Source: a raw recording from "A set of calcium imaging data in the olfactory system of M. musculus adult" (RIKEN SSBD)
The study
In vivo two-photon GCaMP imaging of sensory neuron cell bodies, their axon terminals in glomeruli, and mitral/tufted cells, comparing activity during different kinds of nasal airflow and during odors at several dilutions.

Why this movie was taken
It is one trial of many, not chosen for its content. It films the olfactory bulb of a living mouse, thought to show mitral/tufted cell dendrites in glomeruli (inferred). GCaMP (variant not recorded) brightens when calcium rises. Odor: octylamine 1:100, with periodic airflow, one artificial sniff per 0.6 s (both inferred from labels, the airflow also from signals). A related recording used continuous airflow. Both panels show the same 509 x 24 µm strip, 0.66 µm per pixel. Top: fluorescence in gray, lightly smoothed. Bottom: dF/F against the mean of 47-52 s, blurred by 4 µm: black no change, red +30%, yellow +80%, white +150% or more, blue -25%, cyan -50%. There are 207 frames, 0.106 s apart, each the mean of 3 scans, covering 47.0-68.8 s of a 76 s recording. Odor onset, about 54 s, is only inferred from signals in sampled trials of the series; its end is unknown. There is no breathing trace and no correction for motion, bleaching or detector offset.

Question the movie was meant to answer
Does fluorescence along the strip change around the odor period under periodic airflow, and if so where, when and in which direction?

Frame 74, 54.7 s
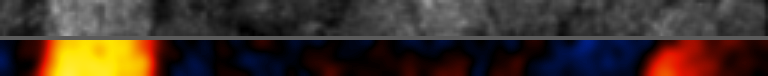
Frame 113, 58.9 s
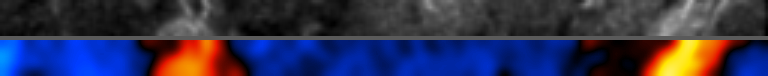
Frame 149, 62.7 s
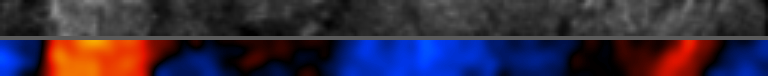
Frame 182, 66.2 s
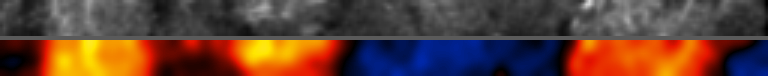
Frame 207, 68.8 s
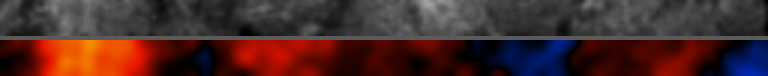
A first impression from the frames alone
At about 60.7-61.3 s the active map is exchanged for a nearly complementary one. Frames: at 60.7 s the narrow territory and oblique band are high and the neuropil between the narrow territory and mid-strip is suppressed. At 61.3 s the narrow territory is at or below baseline, its neighbour pulses, mid-strip is at its deepest (about -25%), and tissue beside the band brightens. The switch takes about one sniff at sites hundreds of micrometres apart. Inference: a common change in the odor supply is the simplest trigger. The exchange suggests an off-map distinct from the on-map rather than simple decay. Slow clearance recruiting more sensitive receptors is the main rival.

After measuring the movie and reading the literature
When odor probably stops, different bulb patches light up
In 4 of 4 recordings of what seems to be one strip of mouse olfactory bulb, patches excited by an odor dropped within about one sniff, probably when the odor ended, and two patches that then sat below or dipped below baseline brightened over the next seconds.

What is missing comes first. There is no valve trace, odor-free trial, weaker odor or varied odor duration, so cause and mechanism are untested. All four trials seem to show one field in one mouse.

What is seen is robust. At 60.7-60.9 s the response pattern changes abruptly in 4 of 4 trials: the one-sniff map step is 0.155-0.160, against at most 0.050 before odor and 0.068 during it. In the main movie the narrow territory falls from +34% to -3% and mid-strip from -5% to -25%. Their shared neighbour then rises from -16% to +40% and the left territory from -15% to +59% over several seconds. The gray panel agrees in sign, and there is no meaningful lateral shift.

Two parts of the first description fail. The maps are not complementary: with the bright band excluded, late-odor and first-sniff-after maps correlate at +0.05 to +0.31, in 0 of 4 trials inverse. And only the loss takes one sniff. Recovery is staged, the neighbour leading in 2/2 periodic trials and the left territory in 2/2 continuous ones; tissue beside the band crosses threshold anywhere from 61.5 to 65.2 s.

Odor offset is the likely trigger. In 2/2 continuous-air trials a 0.6 s rhythm appears only between about 54.8 and 60.6 s and then vanishes from mid-strip. Because air was not pulsed, it probably reports odor pulses. This is inference from the tissue itself.

The mechanism is open. After odor the neighbour is sniff-paced in 2/2 periodic trials (10-11%, growing to 27-29%) and nearly tonic in 2/2 continuous ones, so its drive follows airflow. Residual odor at falling concentration fits that, and fits the left territory's burst, silence and return in 2/2 periodic trials. Concentration-silenced glomeruli are known (PMC11908152). Against it, the neighbour has no onset burst and is still growing about seven seconds later in 4/4, and the left territory is not silenced in 2/2 continuous trials. Release from inhibition that unmasks airflow-driven input is a serious rival.

The nearest opened paper, PMC3578271, already reports OFF responses in 2% of responding glomerular regions. What remains is a repeatable multi-territory example whose pacing depends on airflow. The probable source, Iwata et al. 2017, could not be opened and may already plot it. This is a new case of a known kind.

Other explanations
1. Post-inhibitory rebound or disinhibition unmasking airflow-driven (mechanosensory or basal) input, without residual odor (about 35%). For: C is suppressed during odor and rises after it in 4/4, has no onset burst, and keeps growing 7 s after offset. Against: A under continuous air was mostly above baseline during odor yet also rises afterwards (2/2), though after a brief dip to about -8%. Purely internal rebound without airflow drive is disfavored for C by its pacing.
2. Sensory-neuron effects alone, such as depolarization block or receptor inhibition with recovery (about 12%; overlaps with clearance). Not separable here.
3. Simple decay of the on-response (about 1%). Against: A and C rise above baseline in 4/4.
4. Motion, focus, bleaching, duplicated frames, display or color decoding (about 2%). Against: checks.
5. Slow glial or vascular signal: may contribute to A's smooth hump, untested; cannot give C's 0.6 s pulses.

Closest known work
Nearest opened: PMC3578271 (passages). Two-photon imaging around mouse glomeruli; 2% of 91 responding glomerular regions gave OFF responses, 11% were inhibited. Odor-duration tests proved offset locking in OFF juxtaglomerular neurons. Same: calcium rise after odor offset. Left as new: several neighbouring territories switching together, staged recovery, and OFF-response pacing that depends on pulsed vs continuous air. It has the duration test that is missing here.

PMC11908152 (passages): mitral/tufted glomeruli that rise then fall with concentration, more so in sensitive glomeruli, explained by inhibition. Supports clearance as plausible; passages read do not treat offset.

PMC8059884 (passages): suppressed mitral/tufted calcium is nearly always mirrored by reduced glutamate input; some responses outlast odor. No after-odor map in passages read.

PMC3610170 (passages): apparent offset responses from sniff bursts in awake mice. Differs: in periodic trials here the 0.6 s rhythm persists through offset.

PMC7335155 (passages): antagonism in sensory neurons; offset not found. PMC5890244 (passages): no relevant offset passage.

From memory only, a lead: Patterson, Lagier and Carleton 2013, odor "afterimage" in the bulb.

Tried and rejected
- "Complementary" maps: rejected, 0 of 4.
- "All in one sniff": holds for loss (4/4), not for replacement.
- A fixed order of recovery: rejected; C before A in 2/2 periodic, reversed in 2/2 continuous.
- Frame-by-frame 3 SD crossings gave noisier times, including a spurious F crossing at 60.67 s in movie 9 from the last odor pulse; replaced by sniff averages.
- Off map as replay of the onset map: unresolved. Band excluded, onset vs 64-68 s r = 0.58, 0.20, 0.61, 0.74, driven by A; C absent at onset in 4/4. The onset window is aligned 0.1-0.2 s differently between airflow modes.
- One fixed late-odor map: rejected; r = 0.98 within but 0.19-0.35 across airflow modes.
- A 0.615 s period fitted worse than about 0.599 s.
- A is not perfectly smooth after odor: 7% modulation at 63-66 s in the main movie.

Could processing make it? Color clipping at +150% flattens only the band at onset. The 4 um blur cannot mix territories tens of um wide. Averaging 3 scans (0.106 s) limits timing to about 0.1 s and sniff averaging to about 0.6 s. The unsubtracted detector offset biases amplitude, not sign. The excerpt ends at 68.8 s, so whether C later wanes is unseen. No duplicated frames; epoch-mean shifts at most 0.5 displayed pixel. Axial motion is not directly measured.

